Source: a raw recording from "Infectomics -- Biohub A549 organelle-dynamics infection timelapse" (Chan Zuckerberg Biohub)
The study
Live A549 human lung adenocarcinoma cells carrying fluorescent reporters are filmed by light-sheet and label-free microscopy, with or without virus, to follow organelles over time. This plate has 16 Zika fields (MOI 5, well B3) and 4 uninfected fields (well A3) with this marker. Fields of one well can overlap, so they are not independent replicates.

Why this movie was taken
It is one Zika field of that collection, not chosen for what it shows. Left: fluorescence, green = TOMM20 (mitochondria; inferred, as the archive labels the wells G3BP1), magenta = pAL17, a viral infection reporter. From general knowledge, not the record, such sensors are anchored in the endoplasmic reticulum and move to the nucleus when cut by the viral protease. Right: label-free phase, one plane, same field. 67 frames, 30 min apart, 3 to 36 h after infection; 0.227 µm per pixel. Fluorescence is a projection that may miss part of the cell depth; gamma 0.7, fixed contrast, bright parts can saturate; no bleaching, drift or focus correction. Black (empty): 9-10, 12, 14-16, 21-22, 34-36, 45, 52, 54-55, 61-63, 65. No green or magenta: 18, 28, 50, 56, 59-60; also no magenta: 23, 29.

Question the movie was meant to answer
Do the reporter's location and brightness, the mitochondria and cell shape change over time after Zika virus is added, and if so when and in which cells?

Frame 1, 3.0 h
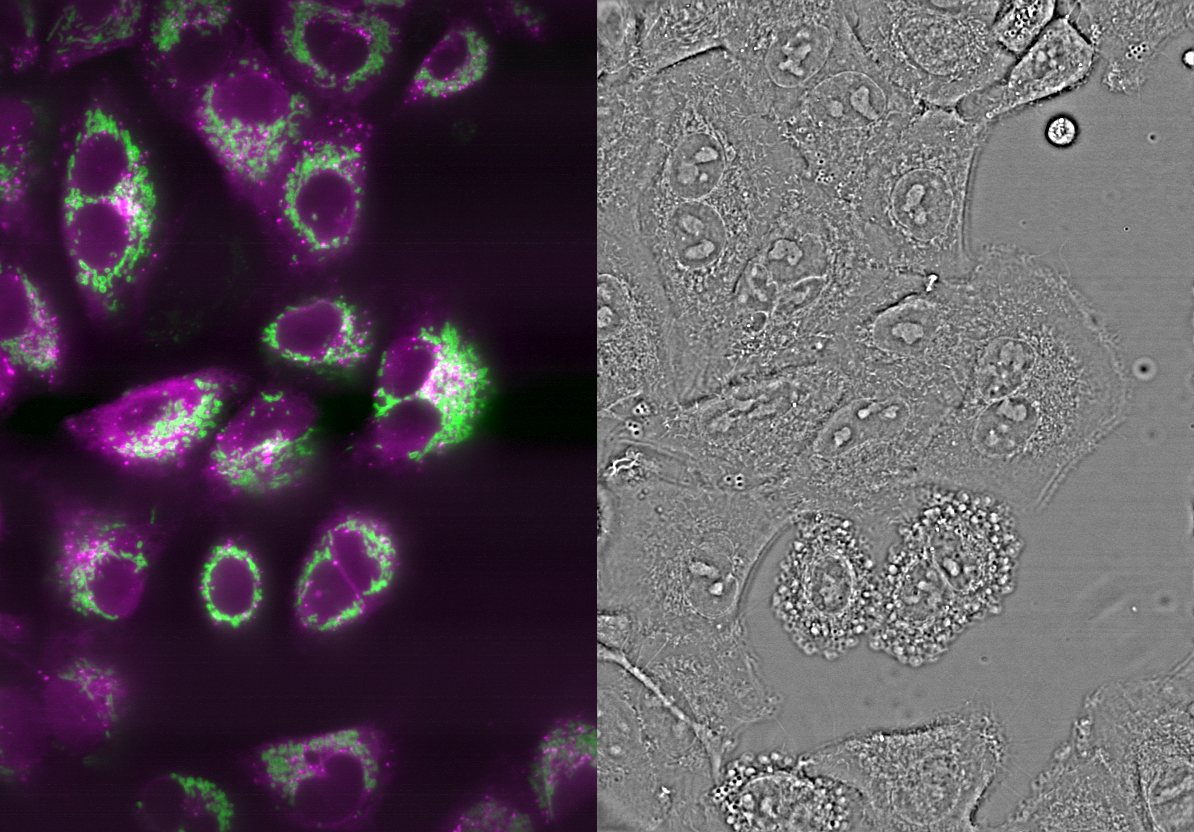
These are A549 lung epithelial cells, most spread in a loose sheet with lamellae reaching into open substrate. TOMM20 marks the outer membrane of their mitochondria, which supply ATP and host MAVS, an adaptor for sensing viral RNA. Zika is known to enter by endocytosis and translate its genome into one polyprotein at the endoplasmic reticulum, where the NS2B-NS3 protease helps cut it apart. If pAL17 works as such sensors generally do, this protease would free it from the reticulum and let it enter the nucleus, so nuclear gain would report viral protein production in each cell, not merely exposure to virus.

At 3 h, no cell shows clear nuclear accumulation: pAL17 lies in perinuclear cytoplasm and bright puncta, with a fainter signal over nuclei that could be out-of-focus light in the projection. This fits a stage before much protease has built up. Expression already differs between cells, so each needs its own baseline. Mitochondria form short rods and threads around the nuclei, densest beside the paired nuclei of one broad cell. Nucleoli are distinct, and several cells look binucleate. A few cells are retracted and covered in blebs or vesicles, with mitochondria tight around their nuclei; this is probably pre-existing stress, since Zika damage usually comes later.

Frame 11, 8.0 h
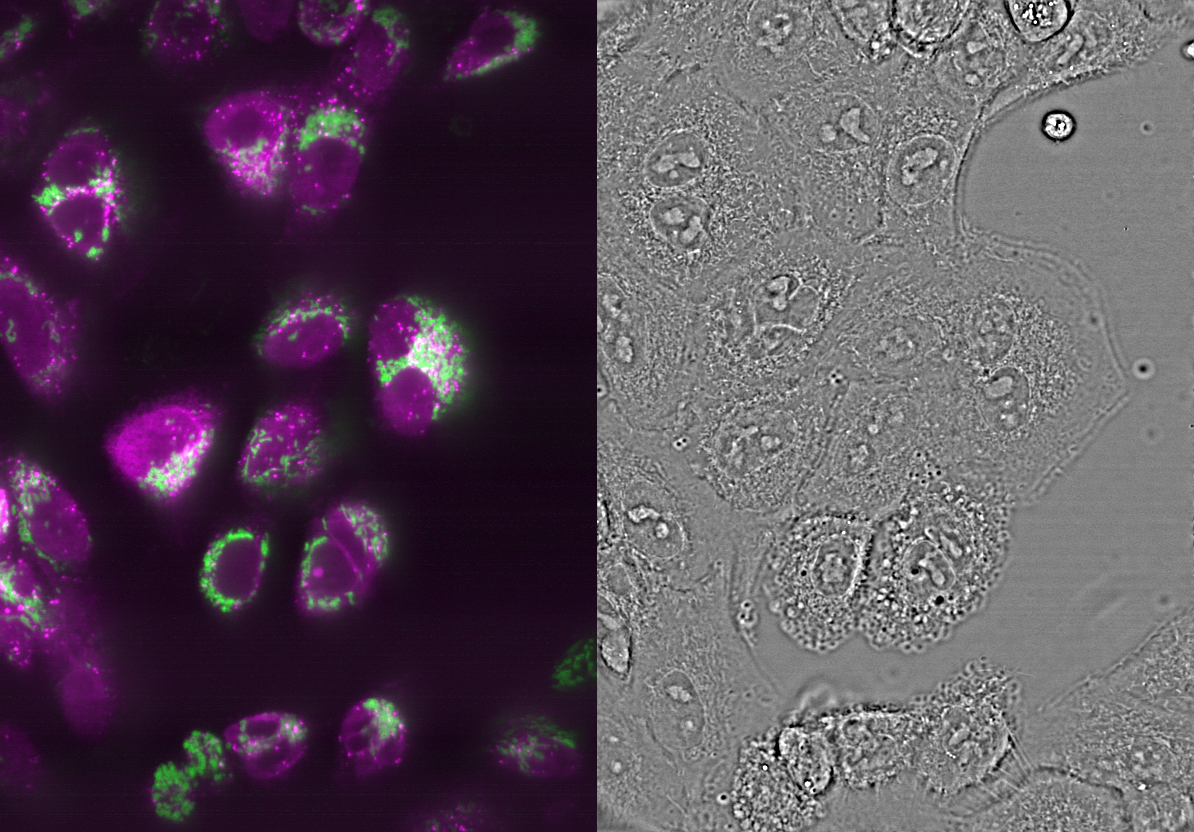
The cell cycle continues after Zika exposure. Below the blebbed pair, a spread cell has rounded up by 3.5 h on retraction fibres, as mitotic cells do while staying tethered to the substrate, and splits by 4.5 h. Its daughters each inherit mitochondria and pAL17, then respread poorly, with blebbed margins. At the upper edge of the sheet another cell is round at 3.5 h and two cells by 4 h. Beside the lower daughters, the low-pAL17 cell that was blebbed at 3 h becomes a smooth sphere with dispersed mitochondria by 5.5 h and forms two mitochondrial groups by 8 h, so it has probably divided too. If its blebbing was stress, it did not stop the cell from entering mitosis.

No cell shows convincing, lasting nuclear entry of pAL17. Nuclei look dark at 4 and 5.5 h but fuller at 4.5, 6.5 and 8 h, even in the brightest cell; because mitochondrial rings thicken and thin in step, focal shifts are the likely cause. Viral protease may still be scarce, but this does not exclude infection. Mitochondria show no sustained collapse or fragmentation.

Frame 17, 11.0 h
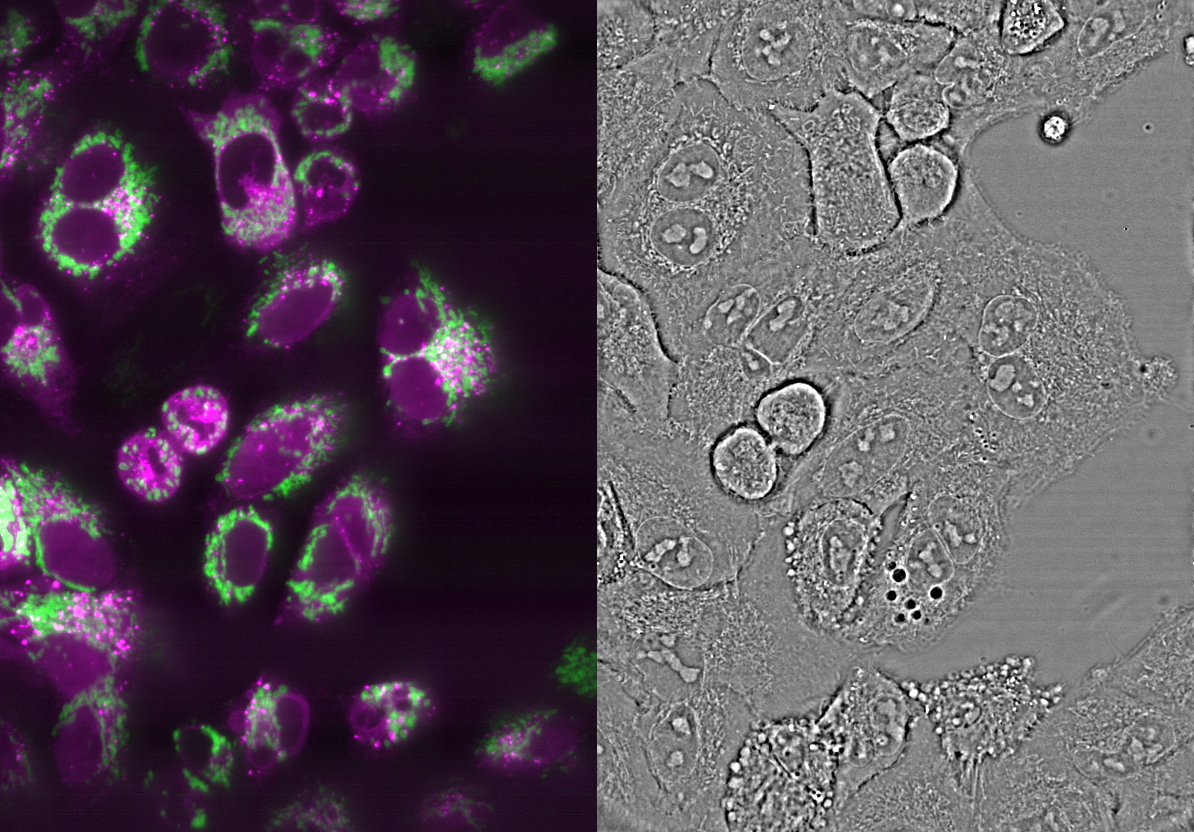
The brightest pAL17 cell divides between 9 and 11 h, so high reporter level has not blocked mitosis. Its two round daughters are still joined, each with a slit that excludes pAL17, probably chromatin not yet decondensed. Their mitochondria are short pieces scattered through the cytoplasm, while interphase neighbours keep threads. In other cells CDK1 activates the fission protein Drp1 at mitosis, so I read this as partitioning, not viral damage. One of the upper neighbouring pair is replaced by two small spheres and has probably divided too; the pAL17-rich cell beside them contracts into a thick block, whether before mitosis or for another reason is unclear.

At 9 h the brightest cell showed a dark nucleus inside a pAL17 rim, as expected of reporter still in the nuclear envelope and reticulum. This supports a focal cause for the fullness at 8 h, and no cell shows lasting nuclear entry.

The blebbed pair changes reversibly: one cell loses its blebs by 11 h while its round vacuoles or droplets enlarge; its partner smooths, then blebs again.

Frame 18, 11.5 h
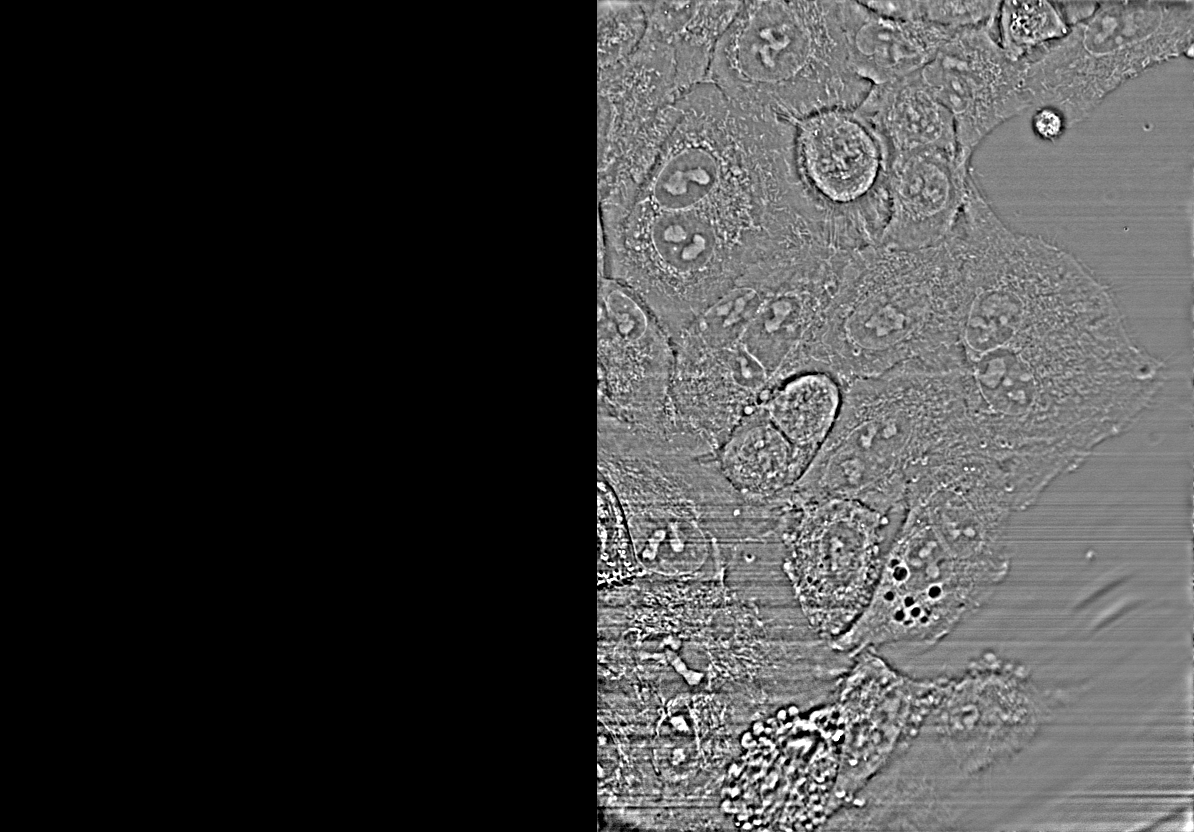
Cell division moves on in two places. The thick, pAL17-rich cell at the top has drawn its body into a sphere within 30 min, leaving a fan of retraction fibres on the substrate. This favours mitotic entry over the alternative I left open, because cortical actomyosin and osmotic swelling round mitotic cells while such fibres keep their place. Chromatin is unlabelled, so a split into daughters is needed to confirm it. The two small spheres beside it have flattened and show nuclei with nucleoli, supporting their reading as daughters back in interphase.

The brightest cell's daughters, round and just touching at 11 h, now press together along a straight contact, and the lower one is already spreading with a nucleus emerging. Focal adhesions and cell-cell junctions are probably re-forming.

The leftmost blebbed cell still carries large blebs or vesicles, but banding there makes their growth uncertain. With no fluorescence at this time, pAL17 entry into the newly formed nuclei and mitochondrial refusion cannot be judged.

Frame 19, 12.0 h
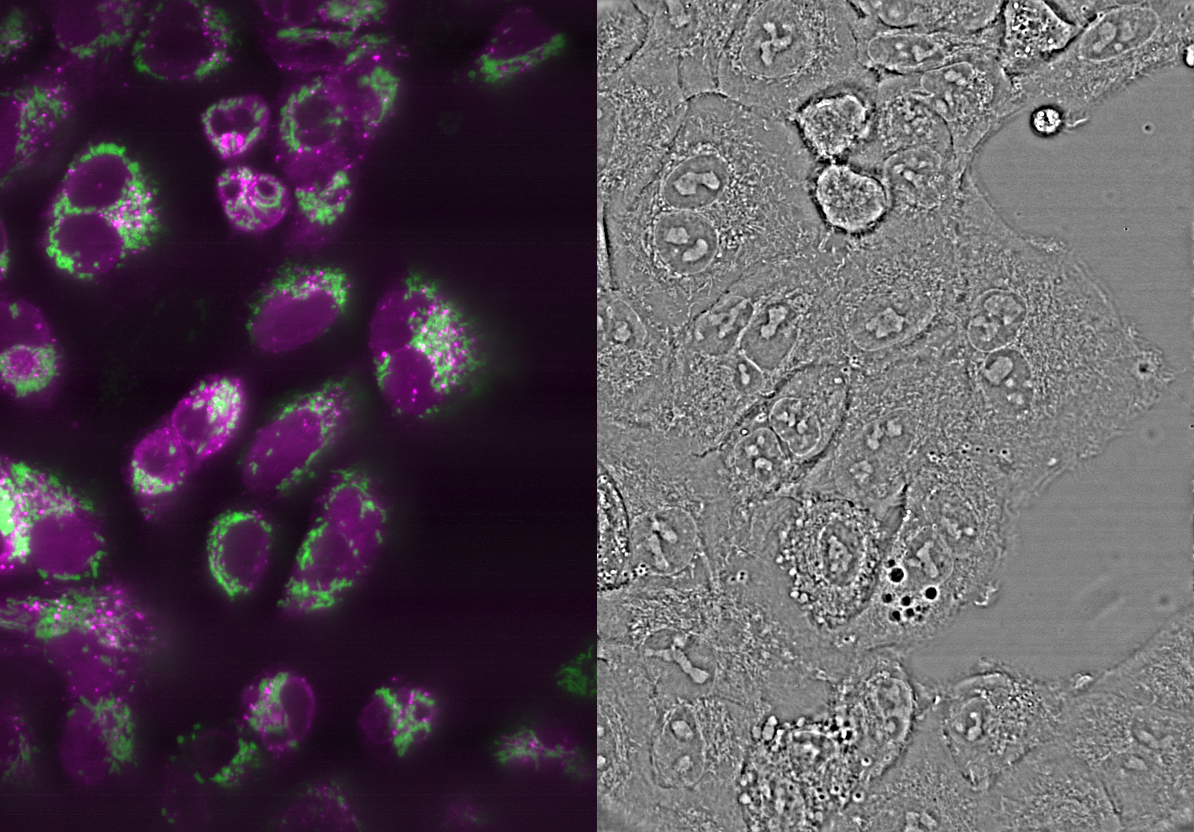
The contracted pAL17-rich cell has completed the split into two, confirming mitosis: the sphere of 11.5 h is now two rough-surfaced round daughters, still close together. Both inherit mitochondria and reporter. Dark, pAL17-poor pockets with curved mitochondria and reporter-bearing membrane around them are probably chromatin with reticulum being reshaped at mitotic exit. In one daughter, pAL17 is concentrated on the side facing its sister, for reasons I cannot tell.

The brightest cell's daughters have flattened and regained nuclei with several nucleoli, so nuclear organisation recovers within about an hour of their joined stage. pAL17 outlines these new nuclei but stays dimmer inside, which suggests that little reporter has been cut free, though import may still be recovering. Some interphase neighbours have diffuse signal over the nucleus exceeding the surrounding cytoplasm. This could be early entry, but similar fullness came and went before, so it must persist.

Interphase mitochondria still form short threads and rods around nuclei. One lower blebbed cell now looks smoother, with distinct nucleoli, again suggesting reversible blebbing.

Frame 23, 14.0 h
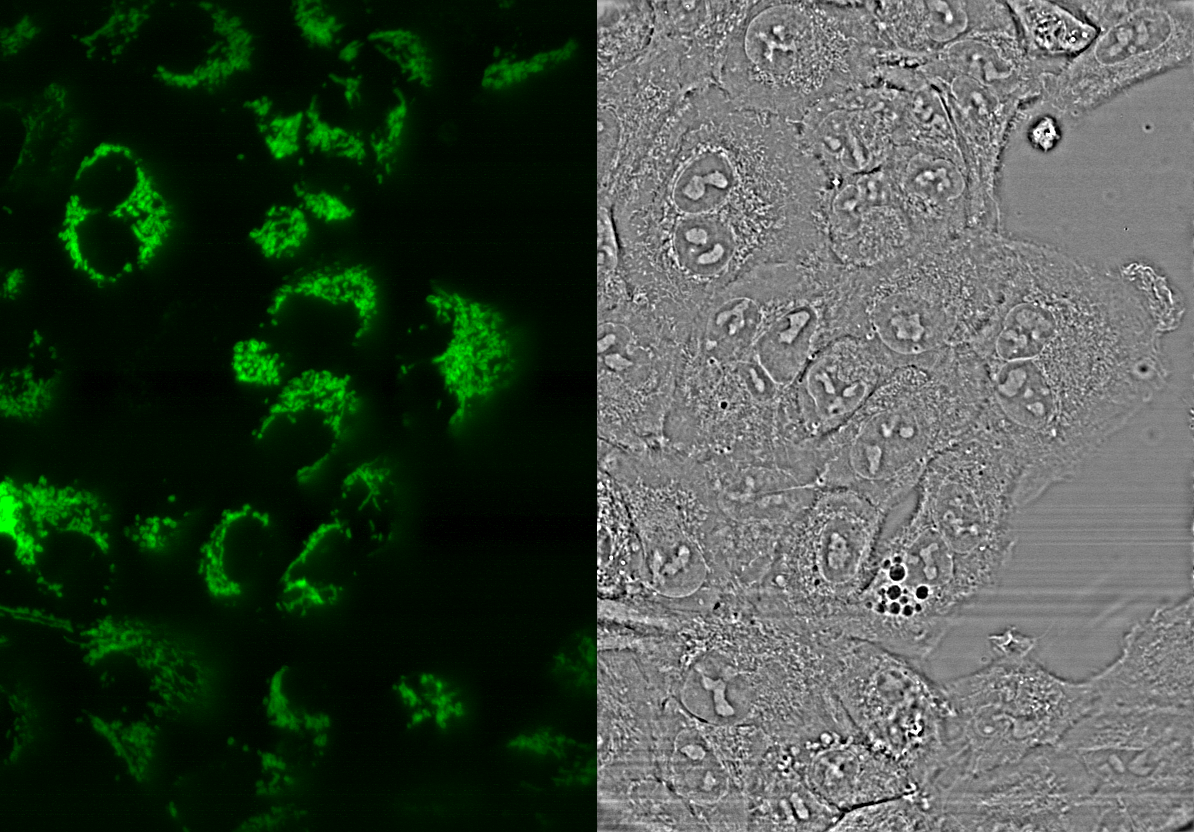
Both recently divided pairs complete their return to interphase. The upper daughters, round at 12 h, have reporter-outlined nuclei beside one-sided mitochondrial clusters by 12.5 h, and by 14 h they lie flat with clear nucleoli. The brightest cell's daughters move apart: one keeps a compact mitochondrial mass beside its nucleus, while the other spreads thinly with scattered mitochondrial pieces. Cortical tension is probably relaxing as adhesions re-form.

At 12.5 h pAL17 fills several interphase nuclei evenly, in the cells beside the brightest cell's daughters and at the lower left, which out-of-focus haze alone explains poorly. Beside the daughters, nuclear signal has climbed from about 0.7-0.9 of the cytoplasm at 9 h to equal it, so these cells are candidates for early protease-released reporter. Both nuclei of the left binucleate cell, in contrast, are still rimmed and at 0.8-1.2 of their cytoplasm, as at 3-11 h. At 14 h pAL17 was not recorded, so nothing can be said about its loss or entry.

Mitochondria remain perinuclear without collapse; their more granular look could reflect focus. The central blebbed cell has smoothed by 14 h, again reversing, while its neighbour keeps its vacuoles or droplets.

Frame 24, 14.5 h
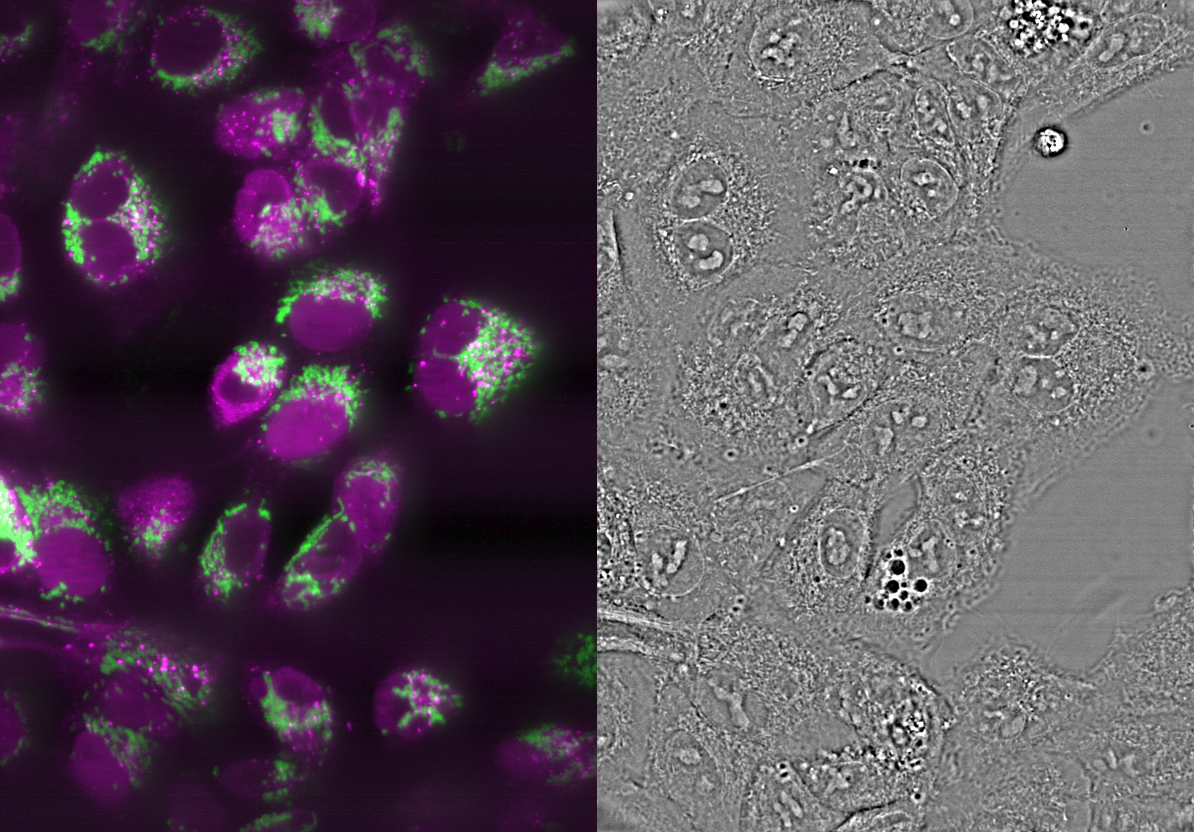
Cells now differ clearly in where they hold pAL17. In the two interphase cells flanking the compact daughter of the brightest cell, and in one at the lower left, the reporter fills the nucleus evenly to a sharp edge and exceeds the surrounding cytoplasm. The daughter keeps a dark nucleus inside bright cytoplasm. Neighbours differing this much at one moment are hard to explain by a common focal shift. In the flanking cells nuclear pAL17 has roughly doubled since 9 h while the cytoplasm gained much less, and in uninfected cells at the same age nuclei stay at or below the cytoplasm. Viral protease is therefore probably releasing reporter in some cells first, rather than a basal nuclear pool being seen. The daughter's nucleus is still dark about 3 h after division, so slow import recovery is now a weaker explanation than little cleavage.

Mitochondria remain perinuclear short rods and granules, without collapse, in cells with either reporter pattern. At the upper edge, a thick cell becomes covered in round blebs or vesicles within 30 min; earlier blebbing reversed, so this need not mean death.

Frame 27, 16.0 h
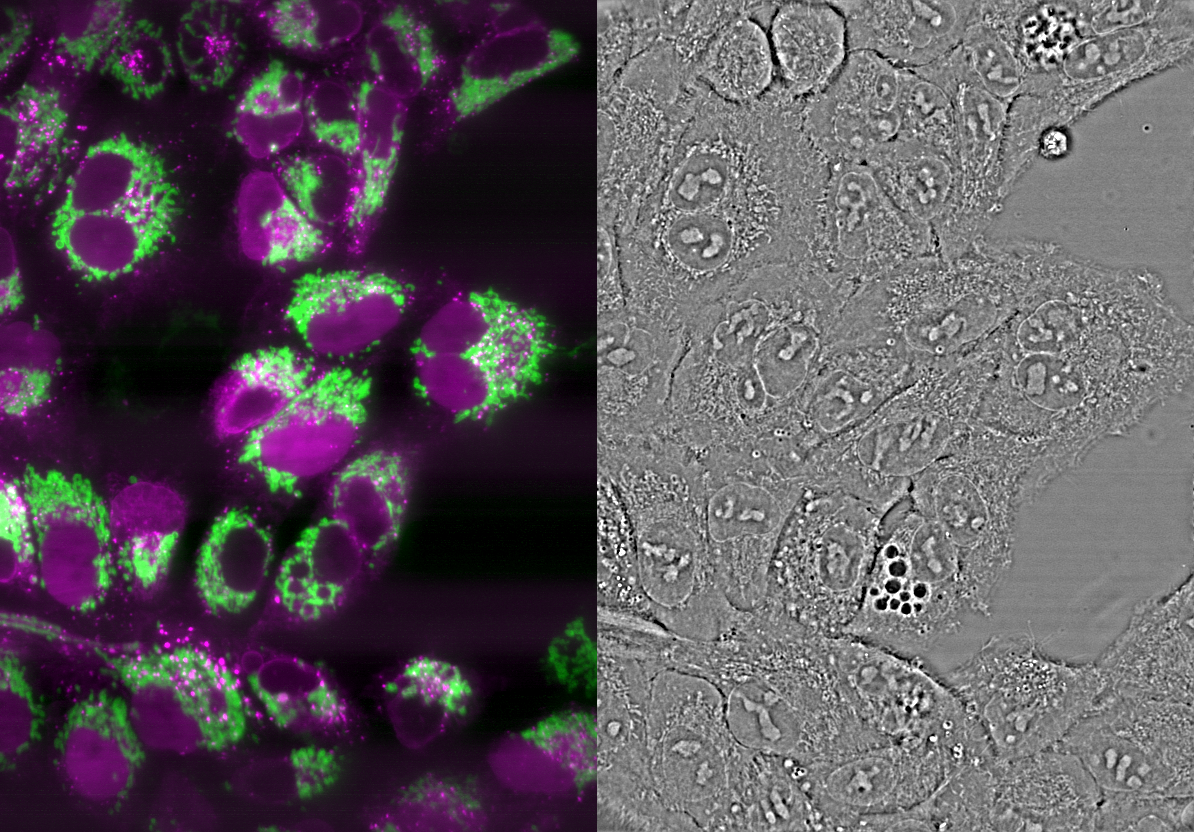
Another cell completes mitosis, so cell-cycle progression continues 16 h after virus addition. At the upper left, a flat cell with nucleoli at 14.5 h retracts and thickens by 15 h, becomes a sphere with a probable chromosome plate by 15.5 h, and is two round daughters by 16 h. Its mitochondria scatter as short pieces and enter both daughters, while pAL17 puncta gather near each daughter's centre, perhaps endomembrane clustered around spindle poles. Both new nuclei are rimmed and dark.

pAL17 keeps its cell-to-cell difference: the brightest filled nucleus stays filled beside the compact daughter's dark one. Nuclear entry is also beginning in the left binucleate cell, whose nuclei hold about 1.2 and 1.7 times the cytoplasmic signal, against 0.8 and 1.2 at the similarly sharp 12.5 h view; some weaker nuclei look emptier than at 14.5 h only because focus has sharpened, which brightens TOMM20 everywhere at once. In the two upper daughters born at 12 h, nuclei are already indented around a reporter-rich, mitochondria-bearing area.

In the cell with vacuoles or droplets, TOMM20 now forms rings around these bodies, so mitochondria are displaced by or contact them. The upper-edge cell remains blebbed.

